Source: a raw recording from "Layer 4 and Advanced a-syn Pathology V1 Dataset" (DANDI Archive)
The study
Alpha-synuclein preformed fibrils, which seed Lewy-like aggregates, were injected into mouse primary visual cortex (V1), and neuronal calcium was imaged there in vivo: layer 4 at 3-6 months after injection, and Thy1-jRGECO1a mice at an advanced stage (11-13 months).

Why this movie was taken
It is a spontaneous activity run, 13 months after injection, in live Thy1-jRGECO1a mouse 1181; the file does not say whether this mouse got fibrils or was a control. Two-photon imaging of jRGECO1a, a red calcium indicator in excitatory neurons, which brightens when they fire and does not label aggregates. Left: fluorescence, fixed contrast. Right: same field, rise above each pixel's 30th percentile in this clip, black 0% to white +13%; fine speckle is noise, embossed edges are tissue motion. Excerpt of raw frames 727-1326 of 3005 (10 per second), 4 averaged per frame: 150 frames, 0.4 s apart, 0 to 59.6 s. Rigidly aligned (largest shift 1 px) and smoothed in time and space, so brief events are blunted; bleaching not corrected. No scale; the view may be rotated or mirrored.

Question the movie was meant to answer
Without a described visual stimulus, does fluorescence in V1 change over this minute, where and when, and are any changes local, field-wide, or attributable to noise or motion?

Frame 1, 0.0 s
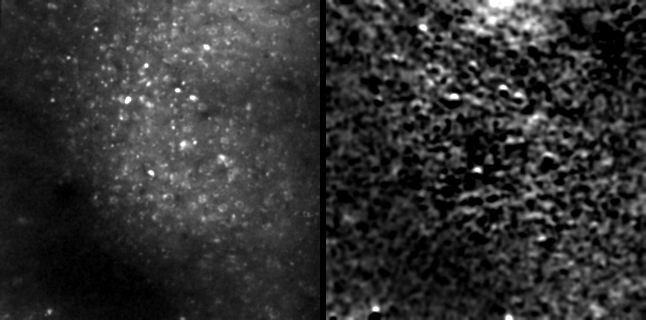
Excitatory neurons in the visual cortex of a live mouse express jRGECO1a, whose fluorescence rises when spikes open voltage-gated channels and calcium enters the cell. Calcium is then pumped out and the sensor lets go quickly: in Thy1-jRGECO1a mice the half-decay after a visual response was only about 0.1-0.2 s (PMC6181368), so a signal that lasts longer here means longer firing or the smoothing of this clip. Many somata show as faint rings because the sensor is largely excluded from the nucleus, and the haze between them is probably neuropil, the mixed dendrites and axons. A few compact, steadily bright spots could be overfilled cells or sensor trapped in lysosomes, as known for these lines (PMC6181368); brightness alone does not mark them as active or as synuclein aggregates. The dim flank may be shadowed by a vessel or lie out of focus.

With no described stimulus, the run probes the cortex's own activity, which synuclein pathology could alter by disturbing synapses, though this mouse's treatment is unknown.

At this moment no soma is convincingly firing. The strongest local rises sit on bright spots as crescents paired with dark edges, meaning the tissue is slightly displaced from its usual position. One diffuse patch at the field's edge is raised by about 8% without that pairing, but it is not alone: the other dim margins are 4-6% above baseline and the cluster only about 1%. Shared neuropil activity, a focus offset or a slow drift at the margins could all produce this, and the time course should help decide.

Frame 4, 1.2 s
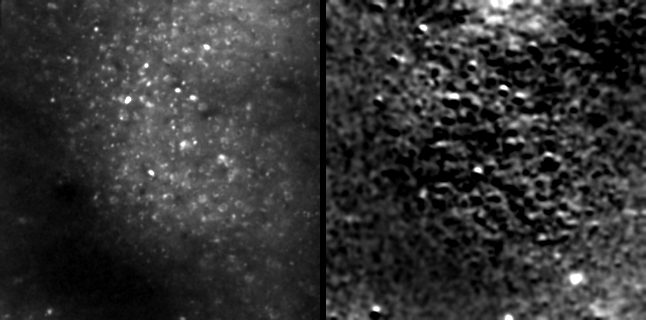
One neuron now appears to fire. A soma-sized spot in the dimmer tissue beyond the dense cluster of labelled cells is barely above its surroundings at 0.4 s, clear by 0.8 s, and by 1.2 s about 30% above its baseline. It is a filled spot with no dark partner and its centre stays in place, while the bright cells nearby keep their paired light and dark edges, so displacement explains it poorly; calcium entering during a burst of spikes is the likelier cause. The climb over about 0.8 s suggests continued spiking, with calcium arriving faster than pumps remove it, though smoothing slows the apparent rise.

The haze around this cell lifts with it, from about 6% to nearly 10% above baseline across that corner, while the cluster does not rise. Neuropil input shared with neighbours could do this, as could a local focus change, since the tissue reaches its largest displacement so far at the same moment. No other soma clearly joins, so somatic firing is sparse so far.

The diffuse patch at the opposite edge has stayed elevated throughout, sinking only slightly. That steadiness argues against a brief burst, but still fits sustained neuropil activity, a slow drift or a shift in tissue position.

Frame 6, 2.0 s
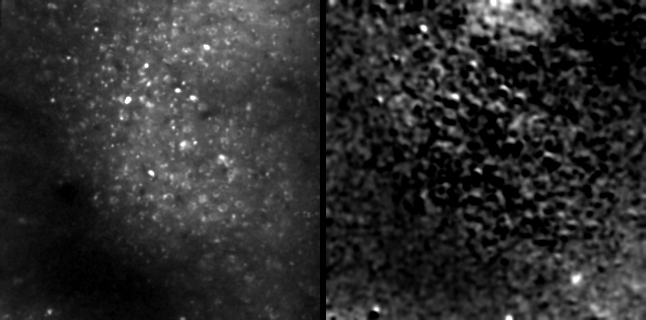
The neuron that appeared to fire is now losing its calcium signal: its soma holds near peak at 1.6 s, then shrinks and dims by 2.0 s while staying above its surroundings. A rise over about 0.8 s followed by a slower fall is what a burst should give once spiking slows and pumps and exchangers outpace calcium entry. The haze across this corner peaks slightly later than the soma, about 12% above baseline at 1.6 s, and falls to about 8% by 2.0 s. That is a large regional swing, and its later peak shows that the surrounding signal is not simply light spilling from the one cell; shared neuropil input could be subsiding.

However, the paired edges across the cluster also soften over this interval, as the tissue moves back toward its usual position. The haze spans a whole corner and the opposite shadowed flank also crests at 1.6 s, so a tilt or depth shift could account for much of it and may contribute to the soma's change. The diffuse edge patch sinks only slightly as the tissue relaxes, so sideways displacement alone does not explain it, though a depth offset or slow drift remains possible. No other soma clearly starts firing.

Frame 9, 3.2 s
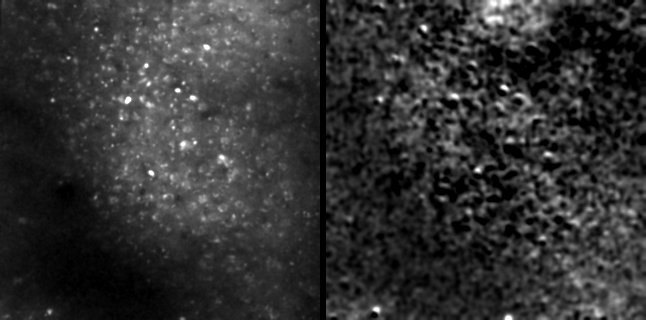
The neuron has now almost finished clearing its calcium. Its soma drops steeply by 2.4 s, leaves only a blurred trace at 2.8 s and nearly merges with its surroundings by 3.2 s, with no renewed rise to suggest further bursts. Its excess over the surrounding haze halves in roughly a second. Smoothing alone would stretch a brief burst reported by this fast sensor to only about half of that, so spiking probably tapered off over a second or more rather than stopping abruptly.

The fall coincides with the tissue relaxing toward its usual position, so motion could have contributed; but the tissue then eases slightly outward again by 3.2 s without the soma brightening, which weakens motion as the main cause, though a depth shift is not excluded.

The haze beside the cell dips at 2.4 s, then partly returns by 3.2 s as much of the field lifts weakly, including the shadowed flank. This broad rise without matching somatic firing could be shared neuropil input, but a small focus change accompanying the renewed displacement is at least as likely. The diffuse edge patch stays raised, outlasting the burst and fitting a slow process or offset better than a brief event.

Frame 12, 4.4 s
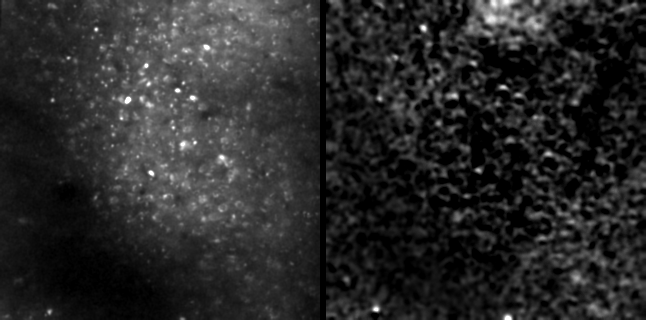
The shared haze of neuropil signal rises a little further and then drains away, without any soma clearly firing. At 3.6 s it is strongest in the tissue flanking the dense cluster, toward the field's edge; it fades by 4.0 s and most of the field is lower by 4.4 s. A rise and fall of this size over roughly a second would fit a weak volley of synaptic input or axonal spiking that briefly loads many fine processes with calcium while few cell bodies reach threshold.

The bright cells keep their paired light and dark edges, in the same direction, while the haze falls. Sideways motion therefore explains the fall poorly, although a small depth shift or a change in blood absorption could still dim the field broadly. In mouse V1 neurons labelled with a calcium-insensitive protein, such absorption changes alone move two-photon fluorescence by about 1% (PMC12119086), close to the change over the cluster here but smaller than that in the corner.

The diffuse edge patch also dips as the haze sinks, but only slightly, so it looks like a slow offset that carries the shared fluctuation on top rather than a region with its own activity.

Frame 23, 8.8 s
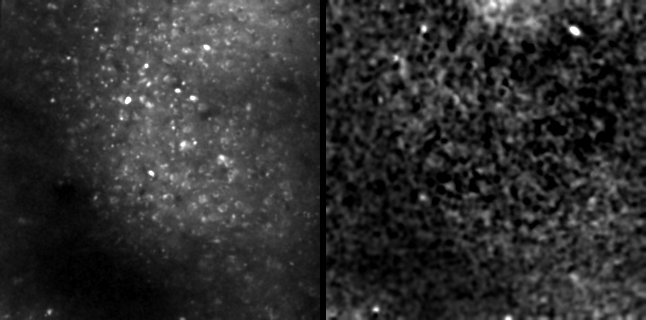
A small bright source appears on the same side of the field as the diffuse edge patch, and it is probably not a neuron firing in place. It is absent at 8.0 s, visible by 8.4 s and strong by 8.8 s, which alone would suit a burst of spikes letting calcium in faster than it is removed. But the spot is drawn out, and between 8.4 and 8.8 s its centre slides by about half its own width along its long axis, while the tissue moves almost not at all: the paired edges on the bright cells have nearly vanished. A fluorescent body moving through the focal plane, such as a blood-borne or other autofluorescent cell or a particle, fits this better; calcium lighting successive parts of one process is a weaker alternative. No neighbouring soma clearly fires.

The tissue itself moves before this: edge pairs strengthen to a peak at 6.4-6.8 s, turn oblique by 7.2 s and relax. Those crescents are displacement of bright cells, not a synchronous burst. The edge patch dips, recovers and dips with the rest of the field, around a slow decline, so sustained local activity there looks less secure.

Weak haze returns as the tissue settles, which could be neuropil input or refocusing.

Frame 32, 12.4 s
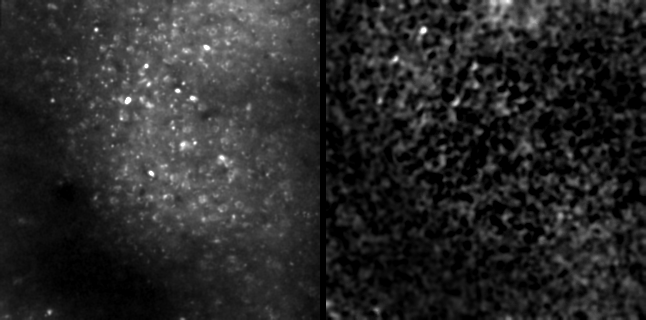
The second compact source crosses a stretch of cortex and disappears: it stays strong through 10.0 s, shrinks by 10.4 s and is gone by 10.8 s. From 8.4 to 10.4 s its centre moves steadily in one direction, by two or more of its own widths and dozens of times the tissue's shift, slowing as it goes. It is elongated along its path while moving fast and round once it slows, and the places it has left go dark behind it. Two cells firing in sequence would light two fixed places, and a firing soma would not move at all, so a fluorescent body carried or crawling through the focal plane is now the best reading, and the spot should not be counted as somatic firing. A vessel-borne cell, another autofluorescent cell or debris cannot be told apart here; sequential calcium entry along a process remains a weaker possibility.

Neuropil haze lifts weakly across the cluster and the opposite flank around 9.6-10.4 s, then sinks by 12.4 s, with no soma clearly joining. Weak shared input is possible, but faint crescents are present on bright cells by 12.0 s, so tissue motion may contribute to the late fall. The edge patch fades along with the field, showing that it is not a fixed offset.

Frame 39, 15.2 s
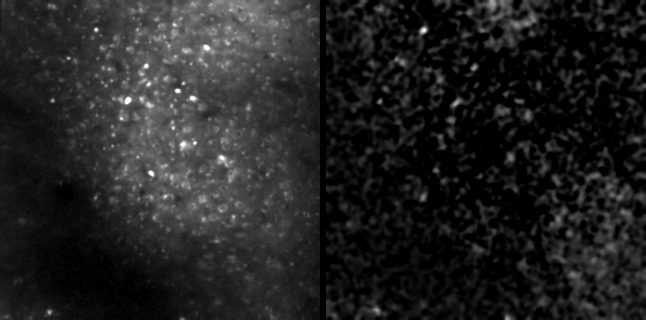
Most neurons are quiet through this interval, and the shared neuropil signal falls to a low level. The haze lifts weakly around part of the cluster at 13.2-13.6 s, drops by 14.4 s and is lowest through the cluster at 15.2 s, while the flank beyond it stays slightly raised. Less synaptic input and axonal spiking would leave less calcium in the fine processes. The loss is uneven, so uniform bleaching or a whole-field change in laser power is a poor explanation, but a small depth shift or more blood absorbing light over the cluster could also produce it.

No soma brightens convincingly. The few compact rises that remain sit mostly on steadily bright cells and keep much the same shape as the haze falls, which suggests persistent displacement rather than firing.

The edge patch holds nearly level to 13.6 s and then falls from about 4% to under 3% by 15.2 s, together with the haze over the cluster. This parallel course fits a slow offset sharing the field's fluctuations better than an independently active patch.

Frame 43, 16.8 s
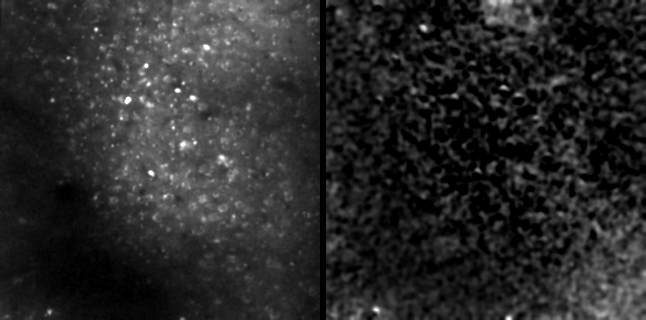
The neuropil signal climbs again at the outer flank of the cluster, while no soma convincingly fires. The haze there is modest and patchy through 16.0 s, begins to spread at 16.4 s, and by 16.8 s is strongest toward the far corner of that flank, with a weaker lift across much of the surrounding tissue. Synaptic input or axonal spiking that loads many fine processes with calcium could produce this smooth, cell-free rise.

The tissue also moves, however. Bright cells draw out into oblique streaks at 15.6-16.0 s, then show paired edges in a different direction by 16.8 s, just as the haze rises. The shadowed flank, where few labelled cells are visible, brightens in the same step by over 3%, which favours a depth or tilt change that reaches the dim margins most. Animal movement might both shift the brain and drive neuropil activity, but behaviour is not shown.

The edge patch begins to recover at 16.4 s and climbs through 16.8 s, in step with the corner and the cluster, so nothing here marks it as a separate source.

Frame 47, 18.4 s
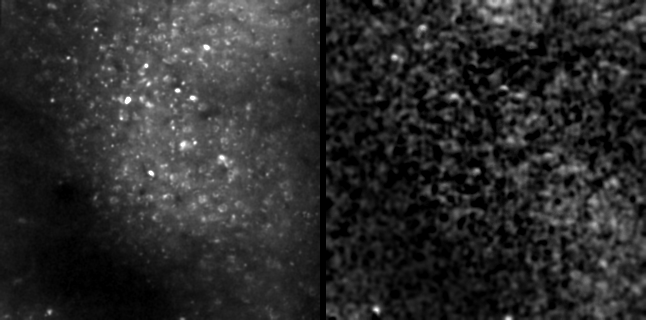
The raised neuropil signal moves inward instead of simply draining. The far corner of the outer flank dims by 17.6 s, while the tissue between it and the cluster brightens gradually, and by 18.4 s a weak, patchy lift reaches the cluster's near side. If this is calcium, activity in fine dendrites and axons has subsided in one region while building in the next, as a spreading or successive input would produce; no soma clearly fires with it.

The shift takes over a second and coincides with the tissue settling. Oblique streaks at 17.2 s give way to softer, less paired edges by 18.0-18.4 s, so a changing tilt or depth could move the brightest zone in the same way, and I cannot separate the two.

The edge patch creeps upward through 18.4 s along with the cluster and intermediate flank, so it is following the shared signal. Two compact rises opposite this flank lie on steadily bright spots, so residual displacement is likelier than firing.

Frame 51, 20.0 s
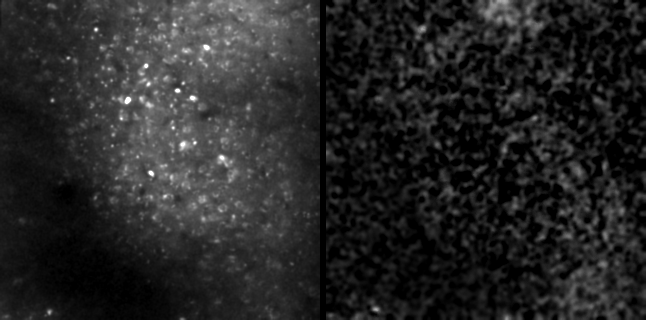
The neuropil signal on the outer flank peaks and drains, again without a convincingly firing soma. The haze between the far corner and the cluster is strongest around 18.8 s, holds patchily at 19.2 s, then falls through 20.0 s, a course that fits fine dendrites and axons clearing calcium as a weak shared input subsides. The far corner brightens again at 18.8-19.2 s and outlasts the inner haze, so my earlier picture of activity moving inward is less secure; two neighbouring zones fluctuating separately fits better.

The compact rises on steadily bright spots fade together by 19.6-20.0 s, supporting displacement as their cause. Because the haze now falls as the tissue settles, settling does not always brighten this flank, although a depth change could still contribute.

The edge patch peaks near 18.8 s and is lower by 20.0 s, falling with the flank though by less. It still looks like a slowly fading offset with the field's common fluctuation added, rather than tissue active on its own.

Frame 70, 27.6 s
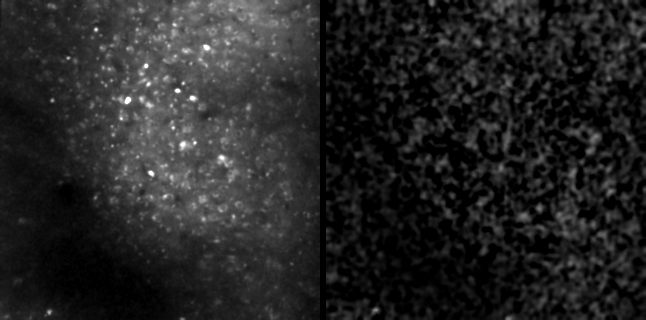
The shared neuropil signal stays low for several seconds, then surges once, with no soma convincingly firing. Haze across the cluster is sparse from 21.2 to 25.2 s, apart from a brief lift confined to the outer flank near 22.8 s. It then rises over much of the field: the cluster crests at 26.4 s and the dim tissue on either side, which gains more in proportion, at about 26.8-27.2 s, before a partial drain by 27.6 s. A volley of synaptic input and axonal spiking could load many fine processes this way while few cell bodies reach threshold.

Tissue motion precedes the surge: paired and streaked edges appear at 24.4-25.2 s and soften by 26.4 s, so refocusing as the brain settles could contribute, especially as the dim margins change most. The compact rise at 26.4 s sits on a steadily bright cell and is gone by 27.6 s; a focus change explains it as well as firing does.

The edge patch sinks to about 2% by 25.6 s, gains about 1% with the surge and eases again by 27.6 s. It now hardly stands out because its slow excess over the rest of the field has faded, not because it ignored the surge.

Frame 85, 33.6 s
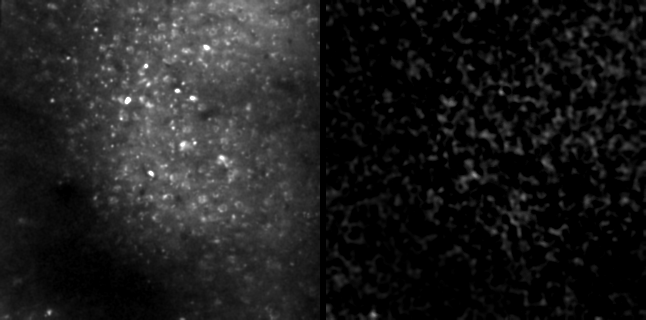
The cortex settles into a quiet stretch: the neuropil signal thins out over several seconds, and no soma convincingly fires. Haze on the outer flank lifts modestly at 29.6 s and mostly drains by 30.4 s, while weak patches linger around the cluster's margin near it. By 33.6 s the far flank has fallen to its baseline or below, and only sparse haze remains across the cluster and neighbouring tissue. Fewer synaptic inputs and axonal spikes would let calcium in fine processes fall this way.

Bright cells show little paired-edge contrast throughout, so sideways motion is a poor explanation for the fall. A slow depth drift or more light absorbed by blood could still dim the field, and bleaching may add a gradual loss, though it would not explain the flank's brief lift at 29.6 s.

One compact rise on a steadily bright spot at the field's border recurs without a burst-like rise and decay, so a small offset is likelier than firing. The edge patch does not clearly return.

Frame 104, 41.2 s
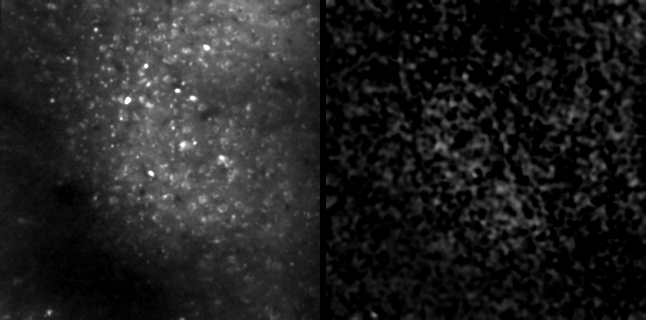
The cortex stays quiet for about five more seconds, then its shared neuropil signal returns, still without a convincingly firing soma. Sparse haze flickers without a lasting trend through 38.8 s, then lifts together across the cluster, its adjoining margin and part of the outer flank by 40.0 s. At 41.2 s it persists in the cluster, strongest in patches within it and at its margin, while the flank's far corner has eased a little. Renewed synaptic input and axonal spiking that loads fine dendrites and axons with calcium would probably give this diffuse rise, and its lasting at least 1.2 s suggests repeated input rather than one brief volley.

Unlike the surge near 26 s, no strong streaking is seen beforehand, and only a small bright-dark pair marks one bright cell at 41.2 s. Sideways motion therefore explains it poorly, though a depth shift or a change in blood absorption remains possible. The recovery also shows that the preceding quiet was not mainly bleaching. The edge patch does not clearly return.

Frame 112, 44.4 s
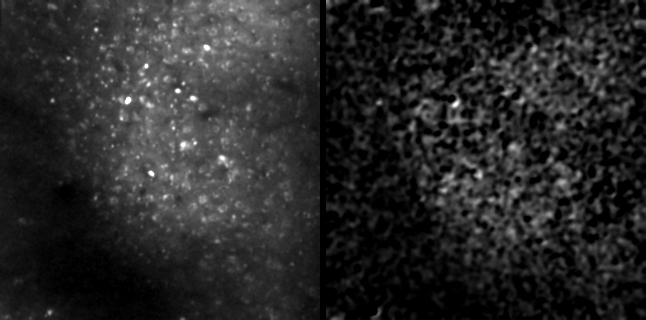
The shared neuropil signal dips and then builds into one of the broadest rises so far, still without a convincingly firing soma. Haze thins by 41.6 s, regains strength in the part of the cluster nearer its lower-signal margin by 42.8–43.2 s, and spreads through the rest of the cluster and the brighter tissue beyond by 44.0–44.4 s. Renewed synaptic input and axonal spiking, recruiting fine processes over about two seconds, could produce this. The shadowed flank stays near baseline, so a uniform change in laser power is a poor explanation.

The tissue also moves. Crescents appear on bright cells at 42.4 s, reverse direction by 43.2 s and turn oblique by 44.0–44.4 s. The strongest compact rises sit on these cells' rims, so they report displacement rather than spiking. Unlike the onset near 40 s, this rise is accompanied by motion, so an accompanying depth change could account for part of it; movement by the animal might also drive both, but behaviour is not shown.

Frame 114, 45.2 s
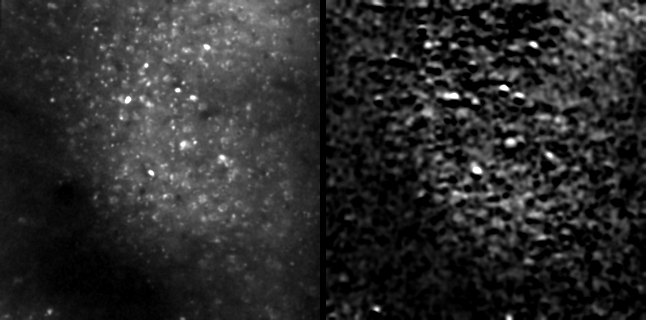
The cortex moves again, and no soma convincingly starts firing. Steadily bright cells across the cluster gain paired light and dark edges by 44.8 s, and these become stronger and nearly parallel by 45.2 s. The clearest crescent has reversed since 44.4 s, so the tissue has swung back past its usual position within about 0.8 s, probably because the animal moved or braced, though behaviour is not shown. Such simultaneous, same-sided brightening reports displacement, not a synchronous burst. One bright cell near the cluster's middle fills in more evenly and was already slightly raised at 44.4 s; firing is possible there, but its rise tracks the motion and a dark margin lies beside it.

The diffuse signal redistributes at the same time. It crests over the cluster near 44.8 s and barely eases by 45.2 s, while the brighter tissue in the corner beyond it keeps climbing, from under 2% at 44.4 s to about 4%. Neuropil in that corner could be receiving its own input, but a rise that grows with the displacement fits a tilt or depth change at least as well, so I cannot separate calcium from movement.

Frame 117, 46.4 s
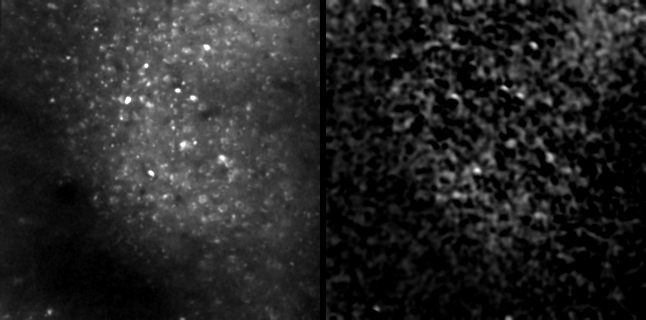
The neuropil signal now drains while the tissue swings back toward its usual position, and no soma convincingly fires. The haze over the less densely labelled side of the cluster thins by 46.0 s, while the bright cells still have strong paired edges, and is mostly gone by 46.4 s. Because the fall begins before the edges relax, returning tissue alone does not explain it; calcium clearing from fine processes as shared input wanes fits, though a depth shift or more blood absorbing light could also dim that side.

In the brighter tissue beyond the cluster, the corner haze strengthens at 45.6 s and persists weakly at 46.4 s, outlasting the nearby loss. That uneven timing suggests separate local neuropil activity or a tilt in focus, rather than a uniform laser change.

The mid-cluster bright cell that I thought might be firing fades in step with the other bright cells as their crescents collapse, so shared displacement is now the likelier cause.

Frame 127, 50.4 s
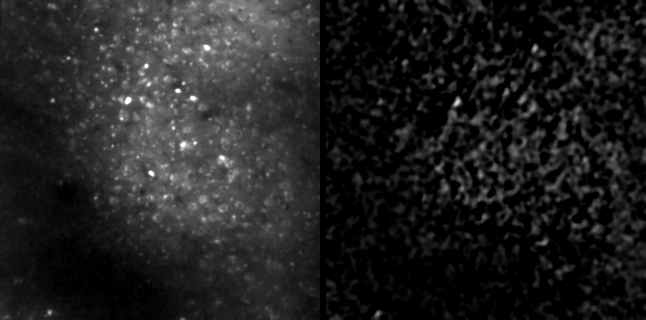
The neuropil signal drains to a low level, lifts weakly, then shifts toward one side of the field, with no soma convincingly firing. The corner haze in the brighter tissue is gone by 47.2 s, and by 47.6 s only sparse signal remains, mostly in the cluster. A soft rise spreads through the cluster and back toward that corner at 48.4 s, when paired edges are weak, so a small shared input to dendrites and axons is plausible. By 50.4 s the less densely labelled side, which had darkened earlier, is raised while the opposite side of the cluster is low.

That last redistribution is harder to assign to activity. Crescents return on bright cells at 49.2 s, change direction by 49.6 s and become oblique streaks by 50.4 s, so a tilt in focus could produce it too. One compact spot on the sparser side brightens to about 8% above its surroundings around 49.2-49.6 s and has lost about half of that by 50.4 s; a brief burst is possible, but its timing matches the crescents, making displacement at least as likely.

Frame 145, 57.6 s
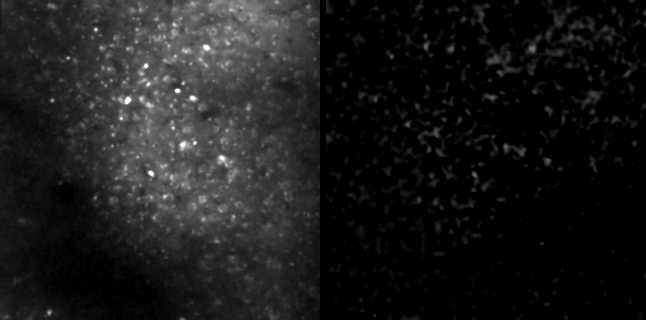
The weak shared signal outlasts the tissue movement and then drains to one of its lowest levels in this minute, with no soma convincingly firing. By 51.6 s the oblique streaks are gone and the haze is more even, having recovered on the cluster side that was low. This supports a focus tilt for the lopsided pattern at 50.4 s. The haze that remains is within about 1% of baseline, too small to claim as dendritic or axonal activity with confidence.

The signal slides downward from 52 s, a little faster between 54.0 and 55.2 s, and by 57.6 s every part of the field is below its own baseline: by about 3% on the less densely labelled side, about 1% in the cluster and least in the brighter corner tissue. The speckle left in the cluster is therefore mostly noise rather than persisting calcium signal. Waning synaptic input would let fine processes clear calcium, and weak paired edges make sideways motion a poor explanation. However, such a coherent regional loss, lasting seconds, also fits slow depth drift or more blood absorbing light there. Bleaching may contribute, but does not explain the uneven loss.

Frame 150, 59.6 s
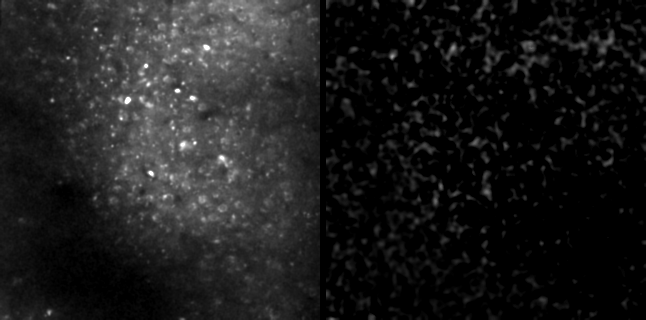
The neuropil signal recovers weakly and briefly, with no soma convincingly firing. Haze is sparse at 58.0 s, then lifts by 58.8 s through the cluster, the brighter corner tissue and the shadowed flank; by 59.6 s most of the lift over the cluster is lost again. The less densely labelled side stays 2-3% below its baseline throughout. A small shared input to dendrites and axons could do this, but the rise is under 1% over the field and close to the noise, and a slight tilt in focus could also favour one side. The partial recovery shows that bleaching alone did not cause the preceding loss.

One steadily bright cell near the corner tissue broadens by 58.8-59.2 s into a soma-sized rise without a clear dark partner. It was already raised at 57.6 s and barely decays, so a focus change is at least as likely as weak firing.

Across this minute, convincing somatic activity was limited to one neuron, near the start. The second bright source, which travelled, was probably not a firing soma; most other changes were diffuse, and many coincided with motion.

